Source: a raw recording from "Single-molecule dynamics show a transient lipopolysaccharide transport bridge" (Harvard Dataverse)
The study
The authors film bacteria (inferred to be live Escherichia coli) in which one subunit of the LPS transport machine (LptA, B, C, D or E) carries a dye. By general knowledge, these proteins carry LPS from the inner to the outer membrane. Other recordings use longer frame intervals for spot lifetimes, or induced LptC variants or LpxC inhibition.

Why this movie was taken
It is one of many 0.1 s-per-frame recordings made to track single labelled subunits, here periplasmic LptA in untreated cells, with no stimulus. Yellow to white: labelled LptA (tag and dye unknown) by TIRF, which lights only the cell side next to the coverslip. Blue: cell bodies from one inverted phase-contrast still taken about 42 s earlier, repeated in every frame and possibly offset. 150 frames, 100 ms exposure, 0-15.2 s, the start of a 51 s recording. The view is a spot-rich 30.7 µm square, 0.080 µm per pixel, lightly smoothed, background-subtracted, with fixed contrast; the brightest objects saturate. There is no bleach or drift correction. Spots can vanish by bleaching, blinking or leaving the lit zone; some may be dye on the glass.

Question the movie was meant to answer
Where do labelled LptA spots appear relative to the cells, how does each move, if at all, from frame to frame, and how long does it stay visible?

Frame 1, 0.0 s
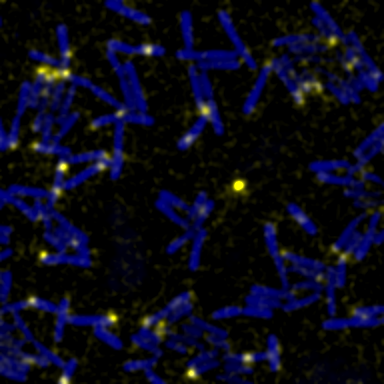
These rod-shaped bacteria, inferred to be live E. coli, must keep supplying their outer membrane with lipopolysaccharide (LPS). From other work, LptB2FG with LptC extracts LPS from the inner membrane using ATP, LptA carries it across the periplasm in a protein bridge, and LptD/E inserts it into the outer surface. The experiment asks whether single LptA molecules stay put, as expected when held in a bridge, or wander. A free periplasmic LptA should travel far enough in a 100 ms exposure to smear into haze, so a compact spot favours LptA that is bound or slowed, though one frame cannot prove it.

At the start, untreated cells lie singly and in packed groups, and many carry no distinct LptA spot. Where spots occur, many sit at cell ends or where cells touch, with others along the cell sides; fainter signal over some cells could be mobile or out-of-focus LptA, or autofluorescence. Brightness varies widely, so the strongest spots probably hold several dyes. The polar bias is tentative, because the cell image was taken earlier and may be offset. The brightest object lies away from any cell and is probably dye or debris on the glass, a warning that some spots beside cells may be too.

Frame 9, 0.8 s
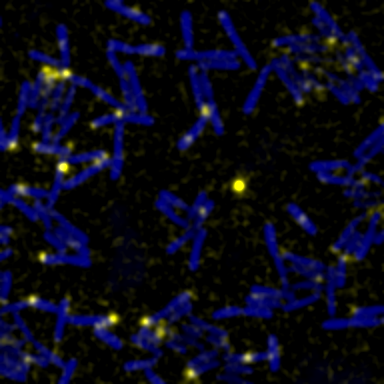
Two behaviours of LptA now separate: some spots hold still while others come and go within tenths of a second. Spots at several cell ends and contacts, and on a short cell's side, stay within about a spot's width for 0.8 s. Free periplasmic LptA should explore much of a cell in that time, so these molecules are probably anchored, as a bridge joined to LptD/E in the outer membrane would be. Persistence alone does not prove this, since the off-cell object is equally still.

Other LptA signals are brief. A spot midway along one cell fades by 0.3 s, and only weak, broader signal returns near that place by 0.8 s; a spot at a cell junction also disappears by 0.3 s. Another emerges on a nearby cell by 0.7 s, which bleaching cannot explain: LptA may have been captured there or entered the lit zone, or its dye blinked on. In the packed cells, spots rearrange too closely to link individual molecules.

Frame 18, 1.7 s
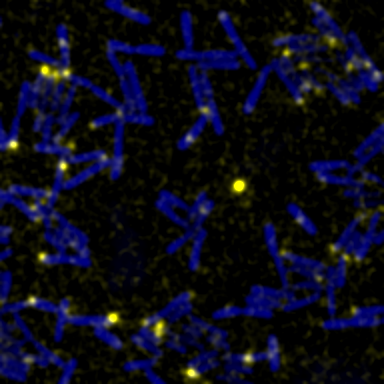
LptA's long-lived spots now mostly lose light without moving. The brightest spot at a cell end in the left-hand group drops sharply between 1.1 and 1.2 s but stays put, and a spot at the end of a nearby short cell lasts to 1.4 s and is gone by 1.6 s. Abrupt loss in place fits dyes bleaching or blinking, or individual LptA molecules leaving a shared site, so disappearance does not show that a bridge came apart. The spot at the opposite end of that short cell brightens to 1.2 s, then dims; bleaching cannot explain the rise.

Elsewhere LptA looks mobile. Along one cell above this group, a weak patch comes and goes, appearing at the end around 1.1 s and farther in at 1.6 s, probably unbound or briefly captured molecules. On a lower cell, signal near one end gives way by 1.4 s to a spot roughly 1.7 µm away, either a fast traveller or a second molecule.

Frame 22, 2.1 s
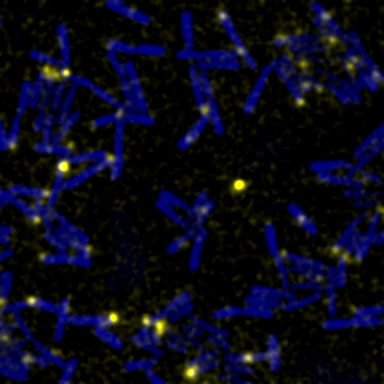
LptA is both leaving and joining fixed sites, so these sites probably hold several molecules, or dyes that switch off and on. At one end of a short cell beside the left-hand packed cells, the signal drops within 0.1 s by 1.8 s, yet a weaker spot stays there to 2.1 s. The brightest spot in the cluster at the cell ends higher in that group falls just as abruptly while its neighbours remain. One dye of several bleaching or one LptA departing fits equally well.

Gains occur too. The spot at another cell end on the left grows brighter without moving, and a new spot appears along a single slanted cell at 2.0 s and holds its place at 2.1 s. Bleaching cannot explain either; capture of LptA, dye recovery or a shift closer to the glass could. At a nearby cell contact, LptA signal is lost by 1.9 s and returns close by at 2.0-2.1 s, either blinking or replacement by another molecule. Many other spots stay put, as expected of anchored LptA.

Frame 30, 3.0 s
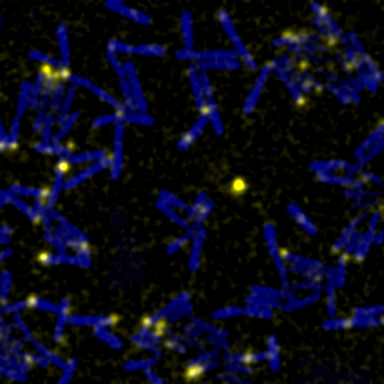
LptA keeps turning over at fixed sites within less than a second, with loss at one cell end and gain at another. In the lower-left cells, the bright spot at one cell end holds until 2.4 s, weakens at 2.6 s and is much dimmer by 2.7 s, yet a remnant stays in place to 3.0 s. That suggests several dyes at one site, with some bleaching or some LptA leaving. At the end of another cell nearby, a weak spot jumps in brightness by 2.4 s, dips, then stays bright from 2.7 s, which favours capture of more LptA or dye recovery over bleaching.

At the opposite end of that cell group, LptA is less settled: signal shifts inward by 2.2 s, fades, and appears as two neighbouring spots at 2.9 s before blurring again. This probably reflects brief binding between short moves, although crowding prevents linking molecules. The spot midway along a slanted single cell is lost by 2.4 s, so retention there was brief.

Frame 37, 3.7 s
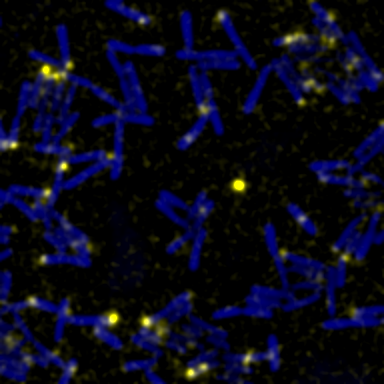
LptA signal returns at a site that had seemed depleted. At the lower-left cell end that dimmed by 2.7 s, the remnant jumps to a bright, compact spot within one frame at 3.1 s and stays bright in place to 3.7 s. A blinking dye, or new LptA binding at the same site, fits better than permanent bleaching or loss there.

At another cell end higher in the lower-left region, LptA spreads inward from the pole while the polar spot is still bright. The spread starts at 3.3 s and reaches about 1.2 µm along the cell at 3.4 s; only then does the pole dim. A separate spot sits about 1.4 µm inward at 3.5-3.6 s and is gone by 3.7 s, leaving weaker signal at the end. Because pole and inward signal overlap, a whole polar group did not move; one of several LptA molecules may have left and been held briefly, or a second molecule passed by.

LptA at the nearby cell contact is compact at 3.1-3.2 s, blurs, and returns weakly from 3.6 s, again suggesting short retention. Many other spots hold position.

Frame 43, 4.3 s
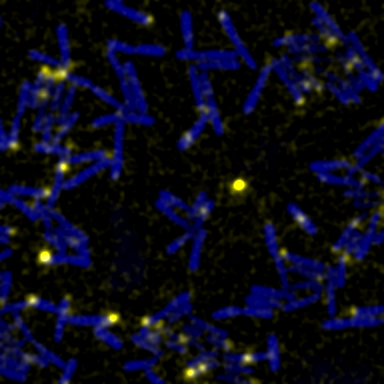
LptA signal rises sharply at one cell end while other fixed sites lose light or flicker. At the free end of a cell on the left, a weak spot fluctuates until 4.1 s, then within one frame becomes one of the brightest in the field and holds its place through 4.3 s. Bleaching cannot cause this. Capture of LptA or dye recovery could, but so large a jump might also mean that the pole moved closer to the glass or that a bright labelled particle landed there, so I would not count molecules from it.

At the nearest end of the packed cells below, a spot alternates between bright and dim from 3.7 to 4.1 s, then weakens without moving. Repeated recovery in one place favours blinking, or small movements in depth, over LptA leaving and being replaced each time.

The brightest spot in the upper-left cluster drops by 3.8 s while its neighbours remain. LptA on a short, isolated cell stays near mid-length, showing that retention is not only polar.

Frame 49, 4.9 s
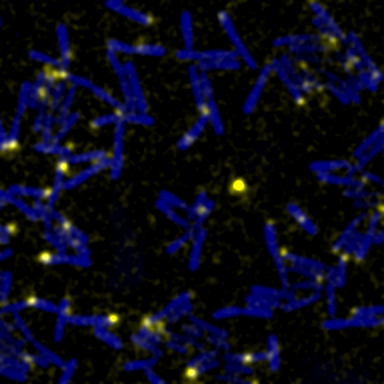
LptA that had gathered at the free end of the left-hand cell is now losing signal in place: its polar spot shrinks and dims from about 4.5 s to 4.9 s but does not move. This decline favours several dyes bleaching or LptA leaving piecemeal, or the pole moving away from the glass, over a single dye switching off, although saturation hides any early steps.

In the packed cells just above, a weak signal at 4.6 s builds over the next two or three frames into a compact spot that holds position to 4.9 s. It is about 3 µm away and apparently on another cell, so LptA from that pole is an unlikely source; local capture, dye recovery or entry into the lit zone fits better.

In the bottom cluster, one of two neighbouring LptA spots is lost by 4.6 s while its partner stays bright, so loss there is local. On the short, isolated cell, mid-length LptA persists.

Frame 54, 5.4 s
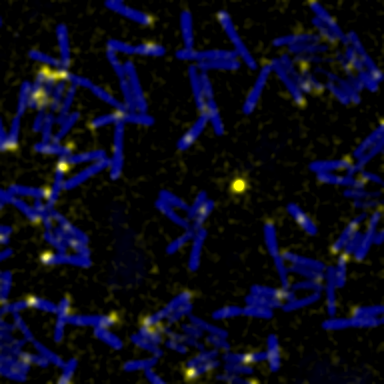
LptA at the free end of the left-hand cell regains light before losing it again: its polar spot brightens in place to 5.1 s, then shrinks by 5.4 s. The rebound weakens my earlier preference for bleaching or piecemeal loss. Blinking dyes, small changes in the pole's height above the glass or LptA exchange fit better, and saturation prevents counting molecules.

In the packed cells just above, the LptA spot that built up from 4.6 s stays compact through 5.1 s and is lost by 5.2 s, leaving only weak signal. It was visible for about half a second, though dye loss could have cut a longer residence short. A weak spot at a neighbouring cell end, roughly 2.4 µm away, is already rising at 5.1 s while the first is still bright, and strengthens at 5.2-5.3 s. That overlap, and the apparently separate cell, make transfer of one molecule unlikely.

On a short cell at the left edge, a second LptA spot is clear by 5.0 s while the first is still visible, then outlasts it. Here too the overlap argues against one molecule moving between the two sites.

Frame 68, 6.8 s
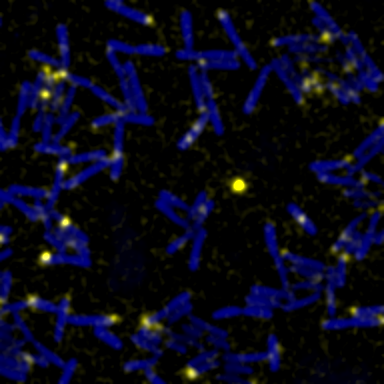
LptA now shows both states within one cell. On a lower-left cell, one spot stays fixed at the end, while separate signal lies about 2 µm away at 6.0-6.1 s, is nearly 1 µm nearer by 6.2 s, and shifts the same way at 6.5-6.6 s. The fixed spot is lost between 6.7 and 6.8 s. The travelling signal is probably unbound or briefly held LptA, and its coexistence with a fixed spot shows that stillness is not imposed by the whole cell.

In the packed cells above the left-hand free end, a spot at the far edge is bright at 5.6 and 6.0 s. Near the site lost by 5.2 s, signal is only weak until a compact spot appears at 6.7-6.8 s, about 0.3 µm from the earlier one. Another LptA binding nearby fits at least as well as recovery of the same dye.

At a cell contact on the far left, LptA brightens at 5.8 s beside an adjoining spot. The neighbour goes within one frame at 6.4 s, as one dye or molecule would; the brighter one fades over 6.4-6.8 s. In the upper-left cluster, a broad patch fades by 5.9 s and a compact spot emerges nearby at 6.8 s, possibly mobile LptA becoming held. The left-hand free end stays bright.

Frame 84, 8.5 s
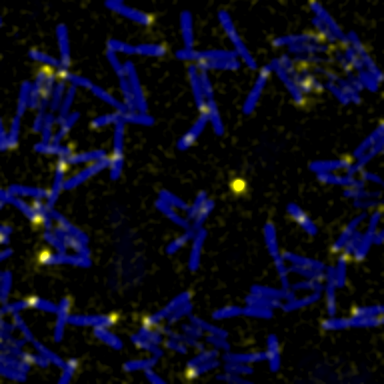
LptA is held at neighbouring places at the same time, so these are separate retained molecules or groups rather than one molecule hopping. In the packed cells above the left-hand free end, the spot seen at 6.8 s is gone by 7.0 s, returns within about 0.1 µm by 7.6 s and is lost again by 8.3 s, consistent with blinking or repeated binding. A second spot about 2 µm away, faint at 7.2 s, is bright by 7.7 s while the first is still visible, and it outlasts it.

On the short slanted cell near the centre, LptA near one end has stayed in one place since the start. A second signal about 1 µm along the same cell lasts only from 6.8 to 7.0 s, leaving the held spot unchanged: probably another LptA passing or pausing. At the end of a longer slanted cell, a weak spot that had stayed fixed for 7 s vanishes within a frame or two at 7.1 s, as one bleaching dye or one departing LptA would.

In the upper-left cluster, the compact spot from 6.8 s is lost by 7.1 s, so any capture there was brief or its dye switched off. At a cell end below and to the left, LptA flares at 7.3-7.5 s, then settles to a weaker level.

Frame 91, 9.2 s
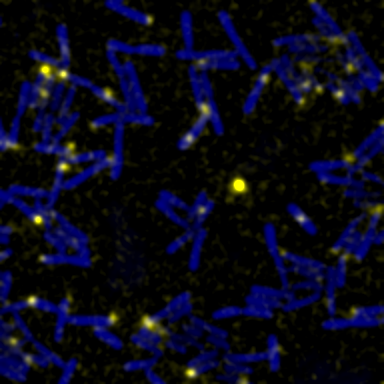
LptA at the left-hand free end flickers and then loses most of its signal, while retained LptA elsewhere barely changes. This polar spot dims from 8.5 to 8.7 s, rebounds in place at 8.8 s and falls over the next three frames to a weak remnant. The rebound again points to dye blinking, a pole shifting in depth or LptA exchange; the final drop alone cannot separate bleaching from release. A strong spot on the packed cells about 3 µm above stays bright, so a general change in focus or illumination is unlikely.

Just above that steady spot, a weaker neighbour lasts to 9.0 s and is nearly gone by 9.2 s. At a cell contact higher up, LptA forms two adjoining spots at 8.6-8.8 s, both largely lost by 9.2 s. In the upper-right pack, by contrast, a compact spot is present by 9.0 s and holds to 9.2 s, probably capture, dye recovery or entry into the lit zone. LptA on the short, isolated cell still stays near mid-length.

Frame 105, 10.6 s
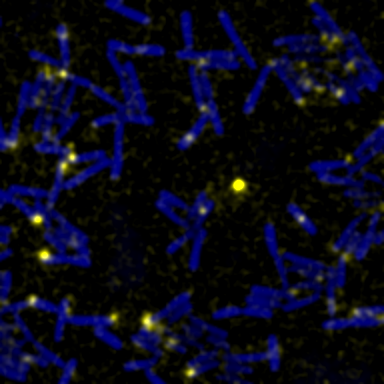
LptA signal returns at the left-hand free end: the weak remnant recovers to a clear spot by 9.4 s, is nearly lost from 9.6 to 10.1 s, then jumps in place to strong signal at 10.6 s, so the fall at 9.2 s was not final. Dye blinking, a pole shifting in depth or renewed LptA binding fits, and the steady spot about 3 µm above again rules against a field-wide focus change.

Around that steady spot, LptA is held only briefly. One spot appears on the adjacent cells by 9.4 s and is gone by 9.8 s, when another brightens on a neighbouring cell. That one fades at 10.0 s as a spot appears about 0.5 µm away by 10.2 s, perhaps a short move followed by another pause.

On the short slanted cell near the centre, a second LptA spot is held from 9.2 to 9.9 s about 1 µm from the first, which does not change. Occupation of both places at once again means at least two labelled molecules in that cell. At the cell contact higher up, a compact spot strengthens by 9.7 s, about 1 µm from an existing one, and both persist to 10.6 s, so LptA is probably retained at separate sites there.

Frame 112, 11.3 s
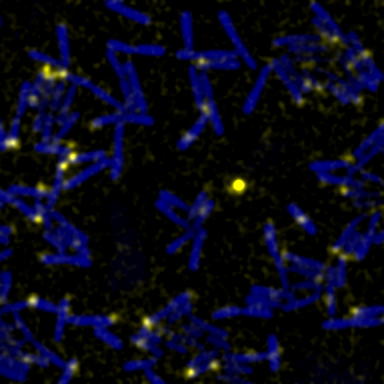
LptA is now lost from the spot that had been steady in the left-hand packed cells: it stays bright to 10.8 s, drops by 11.0 s and then holds in place at a lower level. A step down to a stable remnant suggests several dyes at one site, with some bleached or switched off, or some LptA released. As it drops, a compact spot emerges about 2.5 µm away at a neighbouring cell contact and lasts to 11.3 s. Transfer between the two is possible only if they share a cell, so separate capture or dye recovery is likelier.

LptA at the free end below flickers in place from 10.7 s and is weak by 11.3 s; given its earlier recoveries, this need not be final. Steady LptA at a cell end farther down argues against a field-wide focus change.

In the bottom cluster, a second LptA spot appears by 11.0 s, nearly 2 µm from one that persists, so one molecule did not simply move between them. LptA on the short, isolated cell remains near mid-length.

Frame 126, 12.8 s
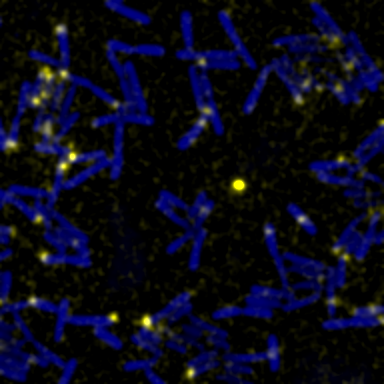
LptA at one short slanted cell near the centre leaves the place near one end where it had been held since the start. At 11.5-11.6 s the spot shifts slightly inward and weakens; at 12.1-12.2 s a second spot shows alongside it; from 12.3 s only that second one remains, about 1.5 µm away, and it is compact and still to 12.8 s. Release, movement through this cell's periplasm and recapture is plausible, but the overlap means that a second molecule, or a hop within one exposure, could look the same.

At the left-hand free end, LptA signal recovers by 11.4 s and stays in place to 12.8 s, so the dimming at 11.3 s was again not a final loss. The compact spot at the nearby cell contact lasts to 12.2 s and is gone by 12.5 s, while the dimmed remnant about 2.5 µm away persists, so that loss is local.

In the upper-left packed cells, a faint, spread patch sharpens from 12.3 s into a bright, fixed spot by 12.6 s, as expected if mobile LptA is captured, although dye recovery could contribute. LptA at a free pole just above flickers from 12.0 s and is bright only at 12.6-12.8 s. In the bottom cluster, the second spot is lost by 11.6 s but its partner remains.

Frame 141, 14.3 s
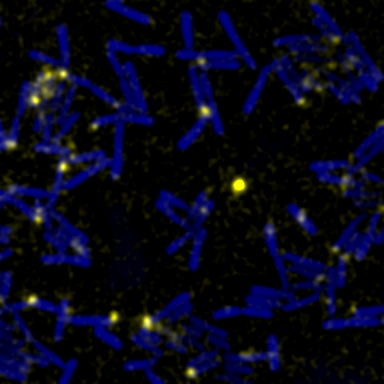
LptA held at neighbouring sites is again lost independently. In the upper-left cells, two spots about 1 µm apart at a cell contact persist to 13.9 s. One then falls to a third of its signal by 14.2 s while its partner stays compact, as expected of dye loss or release at one site. Just above, a broad LptA patch becomes compact by 13.3-13.8 s but is gone by 14.3 s, suggesting brief capture. The spot that sharpened higher in these packed cells stays fixed and bright throughout.

On the short slanted cell, LptA holds its new place to 13.8 s, is lost at 13.9 s, and signal reappears near the original place, about 1.4 µm away, for a single frame at 14.0 s. A jump back by the same molecule is possible.

At the left-hand free end, LptA signal is lost within one frame at 13.0 s. A spot about 1.5 µm inward along that cell flashes for one frame at 13.3 s, after a gap of about 0.3 s. Release from the pole with a pause is possible, but the gap leaves room for a second molecule. The end stays dark to 14.3 s, though earlier recoveries mean this may not be final. Mid-length LptA on the short, isolated cell persists.

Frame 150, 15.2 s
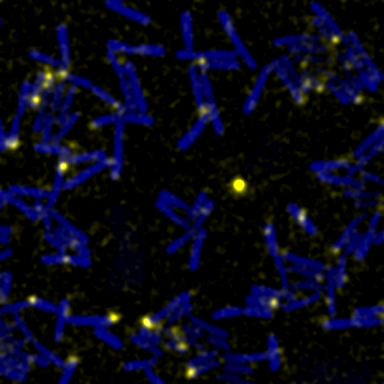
LptA is lost at one site and gained at others while several anchored-looking spots hold, the pattern seen throughout these 15 s. At a left-hand cell contact, LptA stays compact to 14.7 s, weakens at 14.9 s and is nearly gone by 15.1 s. As it goes, a spot builds from 15.1 s on a separate cell about 4 µm away, so local capture, dye recovery or entry into the lit zone is likelier than transfer. In the stacked cells at lower right, another appears at 14.9 s and holds to 15.2 s, as does one at the edge of the upper-right pack.

At the bright cell end beside the bottom cluster, LptA peaks at 14.5 s, dims, then rebounds in place by 15.2 s. Spots just inward rearrange too closely to link.

LptA thus looks mainly retained at discrete sites, with some possible moves between them; on the short, isolated cell it persists near mid-length. Retention fits bridge-bound LptA but does not identify its partners, and visible times are not binding times.

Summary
*E. coli* must keep resupplying its outer membrane with LPS. From other work, LptB2FG-LptC extracts LPS at the inner membrane and LptA carries it through a periplasmic bridge to LptD/E (PMC7237710). In these untreated cells, LptA appeared as compact spots at a minority of sites, often cell ends and contacts, while many cells had none. Several spots held position across the record, including one at a left-hand cell contact, one at a cell end in the bottom cluster and one near mid-length on a short isolated cell (0.0-15.2 s).

Elsewhere LptA signal turned over within tenths of a second to seconds. The left-hand free end jumped in brightness by 4.2 s, then repeatedly faded and recovered until 13.0 s. On a short slanted central cell, LptA held one place from the start to 11.5 s, then was found 1.5 µm away from 12.3 to 13.8 s. On a lower-left cell, signal moved along the body at 6.0-6.6 s while another spot stayed fixed at the end. Steps down to stable remnants (11.0 s) suggest several dyes per site. Bridge-held LptA alongside mobile molecules fits, but blinking and bleaching also contribute: the number of bright spots falls by roughly a quarter over the record.

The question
Partly answered. About nine in ten bright-spot detections lie on or within about 0.3 µm of a cell, an area covering some 40% of the field; the off-cell object is excluded. Many are at cell ends, contacts and some cell sides, although the earlier, possibly offset cell image weakens the polar bias. Of the bright spots, about 60% have a spot at the same site 1 s later and 37% at 10 s, against 1% by chance. A second LptA recording gives similar values (55% and 29%), whereas one of inner-membrane LptC gives 24% and 10%. Fixed sites are thus not simply a product of the method, though one LptC recording is a limited comparison. Movement is clearest on the lower-left cell, nearly 1 µm between frames at 6.1-6.2 s. Other possible moves of 1.4-1.7 µm (1.4, 3.3-3.6, 12.1-12.3, 13.0-13.3 s) are ambiguous, because a second molecule could look the same.

Visible times run from a few tenths of a second to beyond 15 s. They are not binding times: dyes blink and bleach, several can share a site, and the off-cell object is just as still. No partner is labelled.

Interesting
1. LptA signal returns to the same places, notably the left-hand free end (4.2, 9.4, 10.6, 11.4 s). This could mean lasting docking sites, perhaps clustered LptD/E, or simply blinking. Confidence in recurrence is high, in docking low. Fixed-cell photophysics and two-colour LptD imaging would test it.

2. Many strong LptA spots sit at cell ends. In other work, growing cells segregate old outer-membrane proteins toward the poles (PMC9242858), so LptD/E there might hold LptA. Confidence is low, because image offset, pole height and glass-bound dye could contribute. Simultaneous cell imaging, tracking of pole age and an unlabelled control would help.

3. LptA may exchange between held places within one cell. On the slanted cell, two places 1.5 µm apart are lit in turn, overlapping briefly at 12.1-12.2 s, and signal shows near the first again at 14.0 s. At the left-hand free end, inward spots appear while the pole is still lit (3.4-3.6 s) and after it goes dark (13.3, 15.2 s). This could be release and recapture. Confidence is moderate for the slanted cell and low for the free end. Sparser labelling, faster frames and LptA mutants defective in bridge contacts would test it.

